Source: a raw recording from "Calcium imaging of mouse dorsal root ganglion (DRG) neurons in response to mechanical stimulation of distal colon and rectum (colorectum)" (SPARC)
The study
The authors record sensory neurons in thoracolumbar and lumbosacral DRGs still connected ex vivo to the distal colon and rectum, stimulate the bowel mechanically (distension, mucosal shear) and chemically, and map where responding neurons lie.

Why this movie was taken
It is one of many recordings made to collect responses ganglion by ganglion; nobody chose it for what it shows, and it may be uneventful. It shows the L1 DRG of a male mouse, 23 weeks, zymosan group. VGLUT2 sensory neurons express GCaMP6f (brighter when calcium rises); only a small share serve the colon. The stimulus, read from the file name, is probably graded distension (15 to 60 mmHg); onset times are not recorded. Top: widefield fluorescence, reduced in size. Bottom: the same field aligned, showing each spot's rise over baseline relative to its surroundings (black none, white 5%), lightly smoothed; it hides whole-field changes, and focus shifts, movement or debris can light it up. Rings or crescents there when tissue shifts are probably dust. 175 frames, one kept in 12, about 0.2 s apart, over about 35 s (timing inferred from this mouse's other recordings); brief events can be missed. Scale unknown.

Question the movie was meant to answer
Do any neurons in this ganglion change their calcium signal during the recording, and if so where, when and for how long?

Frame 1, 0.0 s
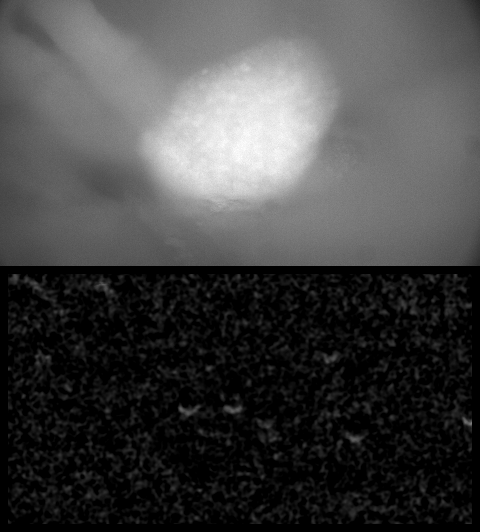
The L1 dorsal root ganglion houses the cell bodies of sensory neurons, each with one axon branch running to the periphery and another into the spinal cord. A few of these neurons reach the distal colon, where stretch should open mechanically gated channels in their endings and trigger action potentials. When those spikes reach the cell body, voltage-gated calcium channels admit calcium and GCaMP6f brightens, typically rising within a fraction of a second and decaying over a second or so. Distension probably tests which neurons encode bowel pressure; zymosan, used elsewhere to inflame or sensitise the colon, may have lowered their thresholds.

At the start, the ganglion appears to be at rest. Its packed VGLUT2 neurons merge into a bright, mottled oval, because baseline GCaMP6f and out-of-focus light add together, and a paler trunk, probably spinal nerve or root, joins one end. Bright flecks near the ganglion's margin could be neurons with high resting calcium or strong expression, but one frame cannot tell. No soma-shaped rise stands out in the change map: the faint crescents share one orientation and also occur beyond the ganglion, which fits dust displaced by slight tissue movement rather than firing. Silence is expected if few cells here serve the colon and distension has not begun.

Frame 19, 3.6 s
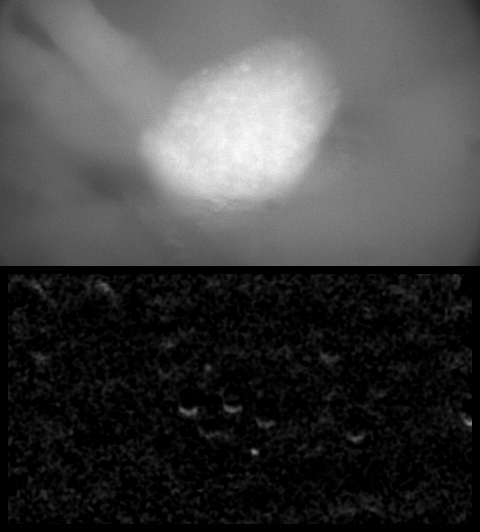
A few single neurons in the ganglion fire briefly and out of step, while most of the population stays quiet. The strongest, near the lower margin, starts at about 3.0 s and is clear by 3.6 s, when a bright fleck marks the same place in the fluorescence image. Another, on the side away from the trunk, is brightest at 1.0-1.4 s and fades over the next second, as GCaMP6f does after one or a few action potentials (back to baseline in 1-2 s in such somata, PMC6513768). A third, higher up on that side, peaks at 2.2 s and is nearly gone by 3.0 s. Its rise is small, but the fluorescence there also climbs well beyond its usual fluctuation, so this is probably a short burst rather than noise. A weaker spot in the upper part nearer the trunk at 3.6 s stays doubtful.

The tissue is still throughout, so movement cannot explain these rises, and the fixed crescents suit dust. Because the cells light up at different times, they look more like scattered, perhaps spontaneous, firing than a shared distension response, although staggered thresholds could also separate them; zymosan sensitisation is possible but untestable here.

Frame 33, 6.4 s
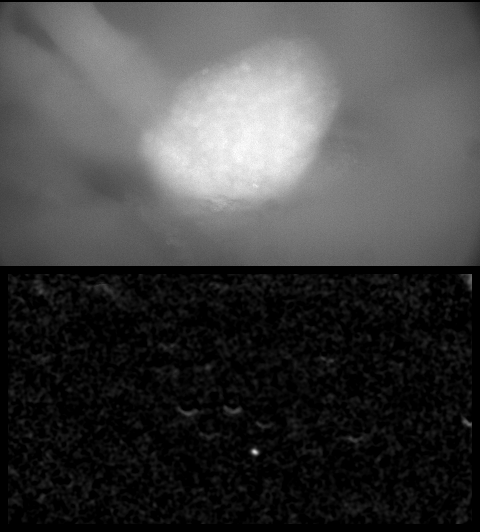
One neuron near the ganglion's lower margin is probably firing repeatedly. Its calcium signal stays near or a little above its 3.6 s level until about 4.8 s, climbs to its strongest at 5.6-6.0 s, and is falling by 6.4 s, while the matching fleck in the fluorescence image stands out more sharply. GCaMP6f usually decays within a second or two of a few spikes, so a rise lasting about 3 s suggests that continued action potentials are admitting calcium faster than pumps and buffers clear it.

The tissue shifts slightly at 5.2-5.8 s, which is why the dust crescents fade, and this overlaps the steepest part of the climb. The shift could mark a mechanical event, perhaps the bowel pulling on its nerve, that adds to the cell's drive, or it could be coincidence. It did not start the response, because the cell had been active for some 2 s before the tissue moved. A focus change helping the last part of the climb is not excluded.

No other soma brightens strongly, though the weak spot in the upper part nearer the trunk flickers again at about 4.6 s. A colonic afferent would fit, but so would ongoing spontaneous discharge.

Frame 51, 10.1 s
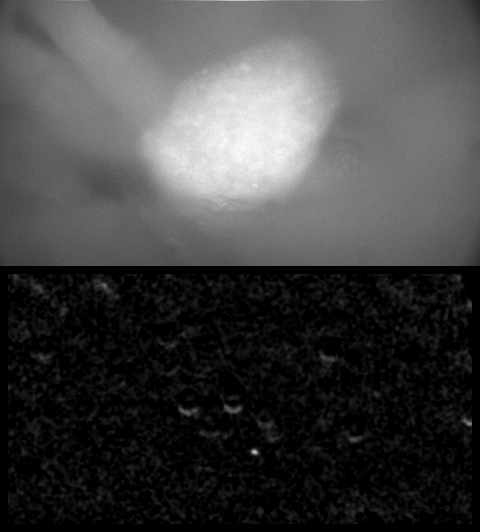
The neuron near the ganglion's lower margin probably fires in repeated bursts rather than one maintained discharge. Its calcium signal drops steadily from 6.0 s, with a time constant of about 1 s, to roughly a fifth of its peak at 7.8-8.0 s, as expected when spiking pauses and pumps and buffers clear calcium. It is still low at 8.2 s, strong again at 8.9 s, weaker at 9.5 s and partly recovered at 10.1 s. The earlier 3 s rise may therefore have been several closely spaced bursts summing, not steady firing.

The crescents change little while this spot falls and returns, which strengthens the case for calcium over tissue shift. The 10.1 s recovery is less secure, because the tissue slips back to its starting position at 9.9 s after about 4.5 s displaced. Irregular bursting suits spontaneous discharge, and the cell's swings within one unchanging displacement show that tissue position alone does not set its firing.

A much weaker, compact rise appears elsewhere along the lower margin, nearer the trunk, from about 7.4 to 9.3 s. It does not follow the crescents, so it could be another neuron firing a few spikes. The spot in the upper part nearer the trunk also flickers near 6.6 and 8 s.

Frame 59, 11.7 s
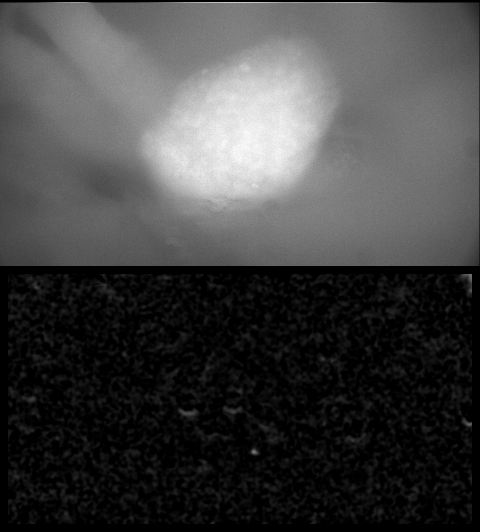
The neuron near the lower margin probably ended one burst at about 10.1 s, fired little for a second or so, and may be starting another. Its calcium signal is still strong at 10.3 s, about half at 10.7 s and about a third at 11.3-11.5 s, with the fluorescence fleck fainter too. This gradual fall, with the same time constant of roughly 1 s as after the first burst, fits GCaMP6f decay once spiking stops and calcium is cleared; the signal has not reached baseline when it turns up again. The crescents hold steady or strengthen through this fall, so the 10.1 s recovery now looks more like calcium than movement.

The modest rise at 11.7 s is less certain, because the tissue shifts in that same frame and the crescents weaken. The shift goes the same way as the one at 5.2-5.8 s, after about 1.8 s at rest, so a repeated pull on the ganglion is possible.

No other soma joins in strongly. The faint spot in the upper part nearer the trunk flickers once more near 11 s, so there is still no sign of a shared distension response.

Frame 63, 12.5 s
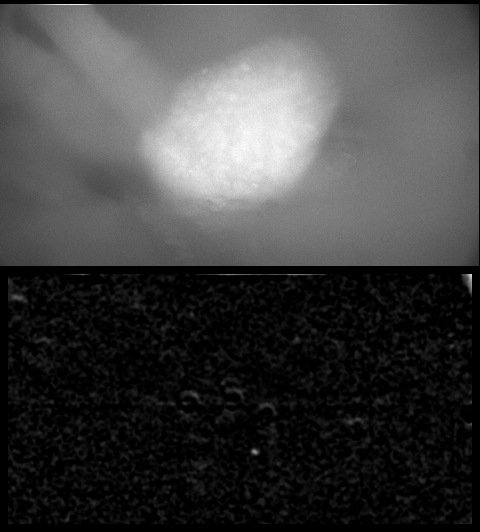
The neuron near the ganglion's lower margin is probably in another burst, so the rise at 11.7 s that I called less certain now looks like its start. Its calcium signal stays up in every frame from 11.7 s and is somewhat brighter at 12.3 and 12.5 s. Holding for about 0.8 s suggests that new spikes keep admitting calcium as pumps remove it.

The tissue is displaced further during this rise than in the first shift, and the dust crescents flip from one edge to the opposite one. The neuron's spot stays compact, in the same place relative to the ganglion, and does not flip, which is good evidence against movement as its source; a focus change remains possible. The burst begins with the displacement, but the previous ones did not, so this may be chance.

A faint, compact speck in the upper part, away from the trunk, emerges at 12.3-12.5 s exactly where a neuron fired at 2.2 s. That coincidence of place makes a weak second response of the same cell more likely than noise. The activity still involves only one or two cells at a time, and its link to distension stays open.

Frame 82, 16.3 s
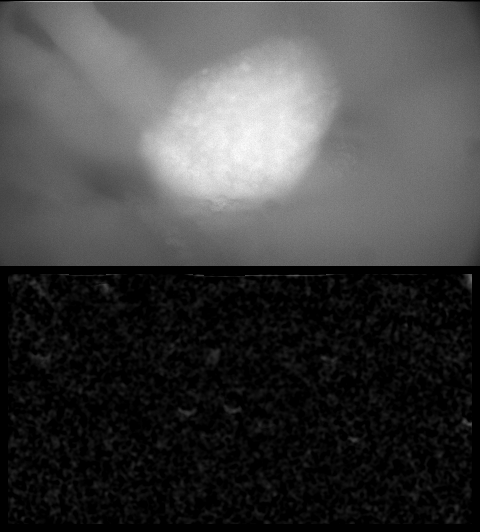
The neuron near the ganglion's lower margin stops firing, or nearly so, and enters its longest quiet spell since it first lit up. Its calcium signal is strong at 12.5 s, clearly weaker at 13.1 s, faint at 13.7-14.5 s and at background from about 14.7 s, a slow decay that fits GCaMP6f as pumps and buffers clear calcium after the last spikes. In the earlier pauses the signal never reached background at all; here it stays there through 16.3 s, about 1.6 s. The dust crescents persist through the fall, so movement is an unlikely cause.

The neuron in the upper part, away from the trunk, stays weakly raised from 12.5 to about 13.7 s and then fades. It was probably firing a few spikes, as it did at 2.2 s.

Both cells fall silent while the tissue is still displaced; it slips back only at 16.3 s. The two shifts so far, each about 4.5 s long and the second larger, resemble the 5 s pressure steps used in this preparation (PMC6513768), so the distending bowel may be pulling on the nerve. If so, neither cell fires through the step, which fits adaptation or discharge unrelated to pressure. A faint patch near the upper margin appears with the 16.3 s shift and is probably movement.

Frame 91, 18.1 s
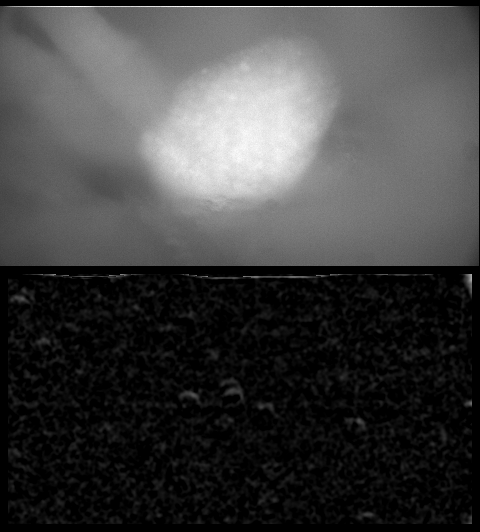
The neuron near the ganglion's lower margin probably remains silent. No compact rise returns at its place, so its signal has been at background for about 3.4 s. Steady spiking would probably keep GCaMP6f raised, so the cell has stopped firing or fires too sparsely to register. That fits adaptation, but also a long gap in spontaneous discharge.

The faint patch toward the upper margin, which I put down to movement, deserves a less firm reading. It stays broad and rounded from 16.3 to 17.7 s, while the dust forms crescents, so it could be a weakly active or out-of-focus soma. However, it appeared with one tissue shift and fades with the next, at 18.1 s, when the crescents flip again, so movement or focus remains at least as likely.

The new arcs at 18.1 s belong to that shift. After about 1.6 s at rest the ganglion is displaced a third time, in the same direction and already further than before. Regular, growing shifts are hard to explain by bath flow and probably mean that successive pressure steps in the bowel tug the attached nerve. No shared response emerges in the gap or at the new onset.

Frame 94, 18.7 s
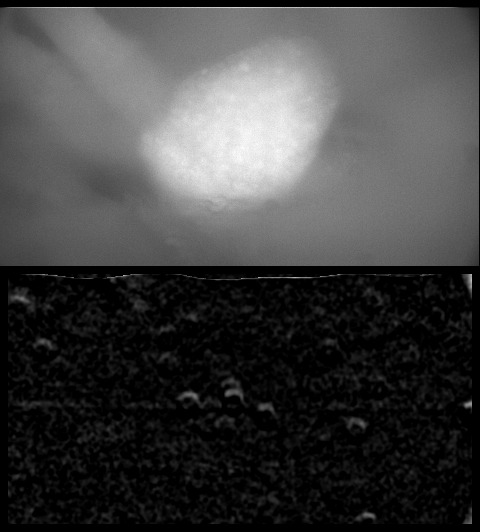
The ganglion shows no convincing new firing in the first 0.6 s of the third displacement, the largest so far. If that shift marks a pressure step, no visible neuron answers it promptly. The neuron near the lower margin probably stays silent, at background for about 4 s, so a lasting drop in its firing is likely, whether from adaptation or the end of a spontaneous spell, but a few isolated spikes could still go undetected.

The arcs sharpen by 18.3 s and then hold, together, with the same orientation, inside and outside the ganglion. Separate neurons would not be expected to brighten as matching crescents, so the tissue has moved and stayed displaced. A faint arc near the ganglion's upper margin, on the side away from the trunk, strengthens with them and is probably part of that movement. A weak patch just beyond the lower margin at 18.3 and 18.5 s is nearly lost by 18.7 s; it is too faint and too far out to count as a responding soma.

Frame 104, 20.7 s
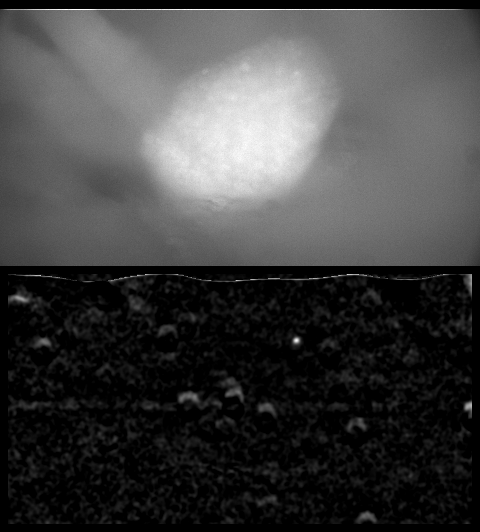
The second neuron, in the upper part of the ganglion on the side away from the trunk, begins its first strong bout of firing. Its compact rise starts between 19.3 and 19.9 s, is clear at 20.1 s and is much stronger by 20.7 s, when a small bright fleck marks the same place in the fluorescence image. GCaMP6f rises quickly after single spikes, so this climb over a second or more suggests further action potentials adding calcium before the first is cleared. The dust crescents barely change and the spot is round, which argues against movement.

The weak rises at 2.2 s and 12.3-13.7 s were at this same place, so a neuron firing repeatedly is far more likely than a drifting particle.

The bout begins more than 1 s after the tissue was displaced. A colonic afferent might respond late to a pressure step, but most stretch-sensitive endings would be expected to fire at its onset, so the timing is only weak support for distension. The lower-margin neuron shows no return, about 6 s after its signal reached background. The two cells are not firing together, which fits independent spontaneous discharge, or colonic afferents with different thresholds or adaptation. No wider response appears.

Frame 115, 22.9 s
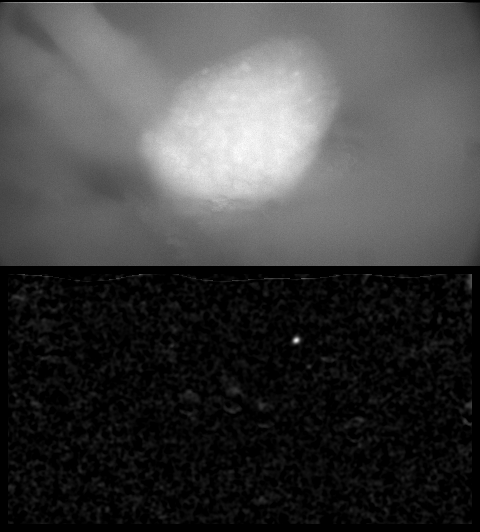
The second neuron, in the upper part of the ganglion away from the trunk, keeps firing, though not evenly. Its compact calcium rise shows in every frame from 20.7 to 22.9 s, but it peaks at about 21.0-21.7 s, falls to roughly half by 22.3-22.5 s and partly recovers by 22.9 s, with the matching fleck present in the fluorescence image throughout. After a few spikes GCaMP6f would probably have decayed well within this time, so more than 3 s of raised signal suggests that new spikes keep admitting calcium. The partial fall marks a lull or slowing, so the cell, like the lower-margin one, probably fires in overlapping bursts.

At 22.9 s the tissue shifts back and the dust crescents nearly vanish, yet this spot stays round and in place. That makes movement an unlikely source and strengthens its identity as a neuron. If the return means that bowel pressure has dropped, the cell does not stop with it.

The lower-margin neuron is still quiet in that better-aligned frame, so its silence, now about 8 s, is more secure. Irregular ongoing discharge fits this pattern better than a simple response to held distension. A faint speck beside it at 22.9 s is near noise, and no wider recruitment appears.

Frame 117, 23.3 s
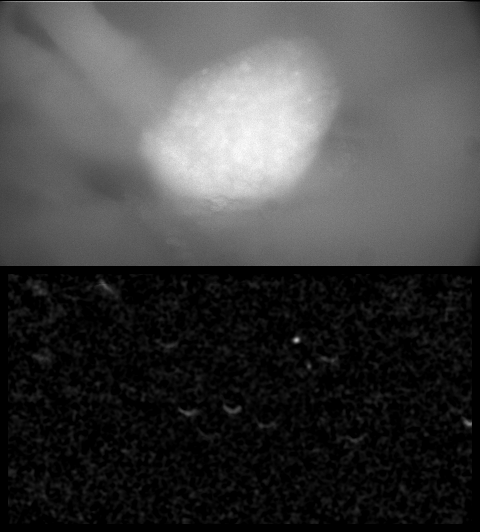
The second neuron, in the upper part of the ganglion away from the trunk, probably remains active, though its firing may be slowing. Its calcium rise is still compact at 23.3 s but somewhat smaller and dimmer than at 22.9 s, as expected if calcium is being cleared slightly faster than new spikes admit it. A 0.4 s change cannot separate the start of a decay from a brief lull, and the tissue is still settling: crescents return by 23.1 s inside and outside the ganglion, and the new streak beside the trunk probably belongs to that shift.

The speck next to this neuron, which I called near noise, persists at 23.1 s and is a little stronger at 23.3 s. It was already present at 22.7-22.9 s, when the crescents had nearly vanished, so a neighbouring soma starting to fire is now more likely than a displaced fleck. The lower-margin neuron stays quiet, and nothing suggests wider recruitment.

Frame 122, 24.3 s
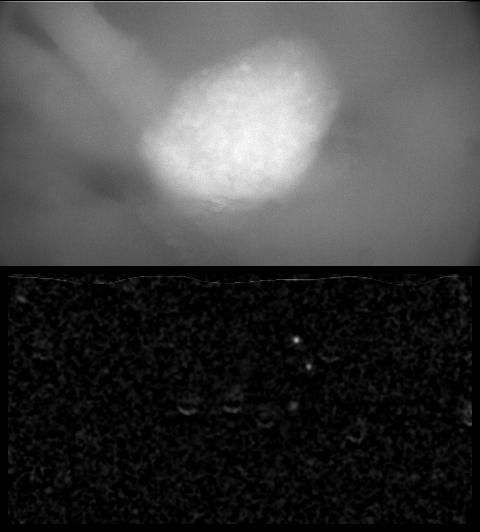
A third neuron probably joins in, just beside the second one in the part of the ganglion away from the trunk. The speck becomes compact and round by 23.7 s and persists at 24.3 s, when the tissue shifts and the dust crescents weaken, so calcium entry during repeated spiking is the better reading. The second neuron dips at about 23.5 s, recovers by 23.9 s and eases again by 24.3 s, so the slowing I suggested at 23.3 s was a brief lull within continuing bursts, and another fall may be starting.

A dimmer, broader patch, further toward the lower margin on the same side, emerges at 23.9-24.1 s and is still present at 24.3 s. It lies where a neuron was active at 1.0-1.4 s, so it is probably the same, perhaps deeper, soma firing again.

The third neuron starts while the ganglion is back at its resting position. If the earlier displacements mark pressure steps, it is recruited between steps, which does not fit a threshold being crossed as pressure rises; spontaneous firing, or an after-effect of the previous step, fits better. The lower-margin neuron, silent for about 9.5 s, does not take part.

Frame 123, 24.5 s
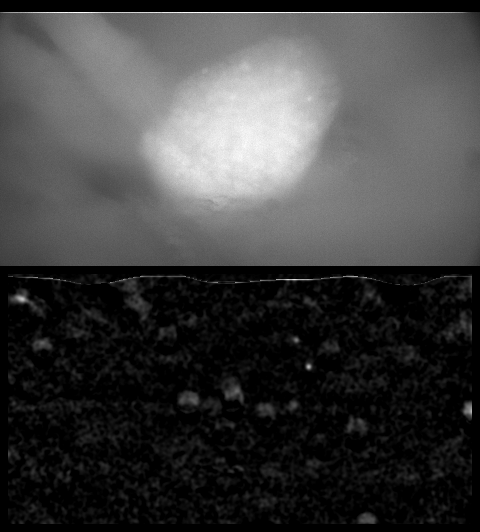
The two neighbouring neurons in the part of the ganglion away from the trunk now diverge. Calcium in the one nearer the upper margin, which had begun to ease by 24.3 s, falls further, and its fleck is much fainter in the fluorescence image. Its partner grows brighter, compact, with a clear fleck. A pause in spiking would let pumps and buffers clear calcium in the first cell while the second fires on, suggesting separate drive rather than one shared signal.

The tissue jumps further than in any earlier shift, and the ganglion's fine texture loses about a tenth of its contrast. Focus may therefore exaggerate the fall, but it cannot be the whole cause, because the decline began before the jump and the close neighbour brightens. Broad patches light up together inside and outside the ganglion, where dust crescents lay, so they are not recruited neurons. This fourth and largest shift continues a growing series, so a pressure step pulling on the nerve is its likely cause.

The dimmer patch toward the lower margin persists. It was visible before the jump, unlike the dust patches around it, so it is probably still a soma. The lower-margin neuron shows no clear return.

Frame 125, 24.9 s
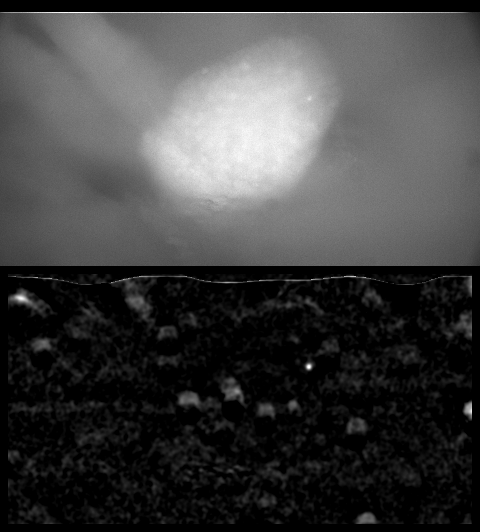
The neuron nearer the upper margin, on the side away from the trunk, has probably stopped firing, or nearly so, while its neighbour keeps going. Its calcium signal is weak at 24.5 s, fainter at 24.7 s and almost lost by 24.9 s. This step-by-step decline looks like GCaMP6f decay as pumps and buffers clear calcium, not a single jump out of focus, since the tissue moved in one step and has held since. The neighbour stays compact and is clearly brighter, with a sharp fleck in the fluorescence image, so its spiking probably continues to admit calcium. Such close cells behaving oppositely argues for separate endings or independent discharge rather than a shared signal.

The tissue stays displaced: patches inside and outside the ganglion sharpen into matching caps with dark undersides, which suits dust. The dimmer patch toward the lower margin, on the same side, keeps strengthening without becoming a cap, so it is probably a soma whose calcium is still rising. The lower-margin neuron shows no return. If this displacement is the strongest pressure step, it finds one neuron already active, one falling silent and one weakly active since before it began, rather than a common onset.

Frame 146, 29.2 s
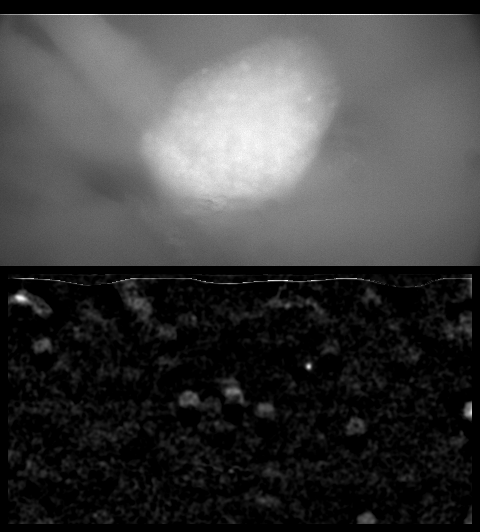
The third neuron to appear, in the part of the ganglion away from the trunk, probably keeps firing for more than 5 s. Its calcium signal stays compact and nearly level from 24.9 to 28.6 s, with a matching fleck in the fluorescence image, so spiking probably balances calcium clearance. Because it was active before the tissue was displaced, tonic spontaneous discharge fits better than a response begun by distension, although added pressure might have raised its rate, since its signal doubled as the displacement began. It is somewhat dimmer at 29.0-29.2 s, as the tissue starts back and the dust caps weaken, so slowing is uncertain.

The patch toward the lower margin on the same side behaves like a neuron: it peaks at 25.1-25.3 s, fades by 26.0 s and is nearly gone by 26.4 s while the caps persist, a response of about 2.5 s. It covers the onset of the largest displacement but started just before it, and the cell fired similarly at 1.0-1.4 s with the tissue at rest.

The second neuron stays silent through the whole displacement, and so does the lower-margin one, now at background for over 14 s. No wider recruitment appears.

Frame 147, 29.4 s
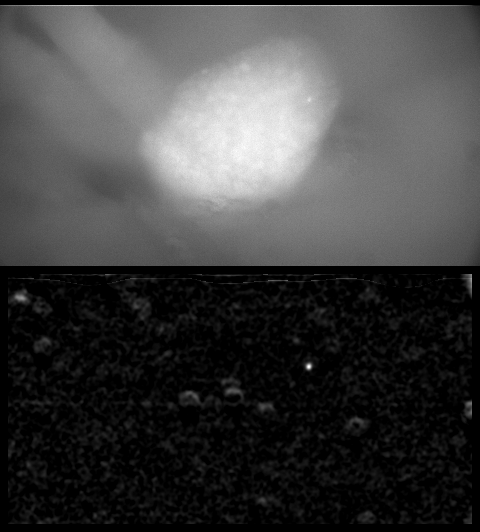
The third neuron, in the part of the ganglion away from the trunk, probably still fires, now over 6 s after it first stood out. Its calcium signal is as compact as before and slightly brighter than at 29.2 s, with its fleck still sharp in the fluorescence image. The dimming I could not interpret at 29.2 s was therefore at most a brief lull, or an effect of the tissue shift, rather than the start of a lasting decay.

The tissue moves again over this 0.2 s, and the dust caps and the patches along the trunk weaken together inside and outside the ganglion. If this return marks the release of the largest pressure step, the cell does not stop with it. The neuron's spot does not weaken with the caps, which favours continued calcium entry over movement.

A faint speck toward the upper margin nearby lies at the second neuron's place and is slightly above its recent level, so that cell may be resuming, but one frame cannot settle it. The lower-margin neuron shows no return, and no wider recruitment appears.

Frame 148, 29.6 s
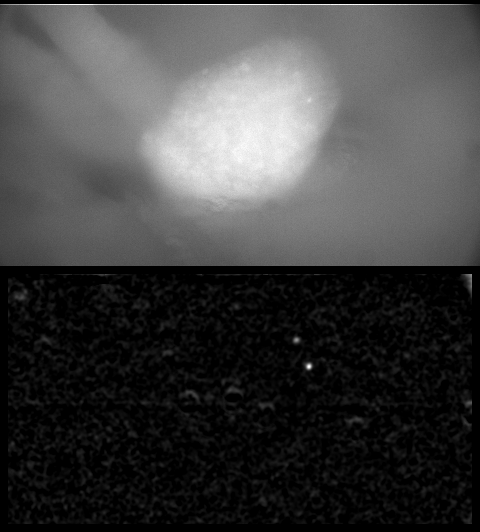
The second neuron, nearer the upper margin on the side away from the trunk, starts firing again after about 4.5 s of apparent silence. A compact, round rise stands out at its earlier place, and the faint speck there at 29.4 s now looks like its start. A climb over these few frames fits GCaMP6f as a burst of spikes admits calcium.

The third neuron stays bright, so the two are active together again, as around 23.7-24.3 s. They could share a drive, or overlap by chance.

The tissue also settles back in this frame: the dust caps thin and the ganglion's mottling looks crisper. The cell therefore fell silent around the start of the largest displacement and returns as it ends. Lost focus is a poor explanation, because its earlier decline began before the jump, took about a second, and left its close neighbour bright. If the displacement is a pressure step, the cell fires at release rather than during it, which is unusual for a stretch-sensitive afferent and may be coincidence. The lower-margin neuron shows no return, so there is still no wider recruitment.

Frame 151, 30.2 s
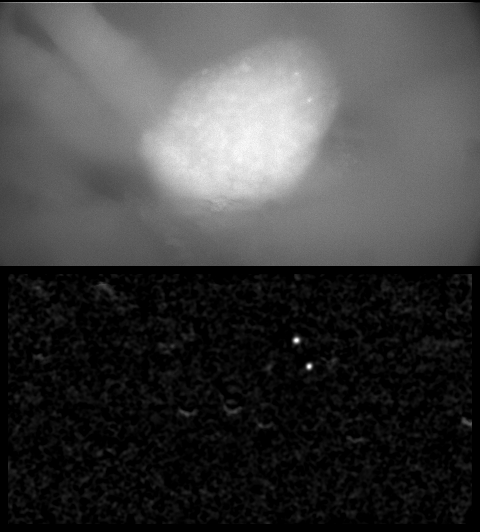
The second neuron, nearer the upper margin on the side away from the trunk, is probably firing a burst of several spikes. Its calcium signal climbs from 29.4 to 30.0 s, most steeply between 29.4 and 29.8 s, and is at its peak at 30.0-30.2 s; its fleck, barely distinguishable at 29.6 s, is now clear in the fluorescence image. Rapid spiking probably admits calcium faster than pumps and buffers clear it, as in its bout near 21 s, whose peak was somewhat higher. Two frames at the peak are too few to tell a sustained train from a short burst that is about to decay.

The third neuron stays bright and nearly level, now over 7 s after it stood out. The dust crescents flip to their opposite edges as the tissue moves, yet both spots stay round and in place, so sideways movement is an unlikely source.

The tissue is now nearly back at its resting position, so if the displacements mark pressure steps, both cells are firing after the largest has been released. Held distension is therefore a poor explanation for the overlap, and independent discharge or an after-effect of stretch fits better. The lower-margin neuron remains silent, and faint specks beside the third are near noise.

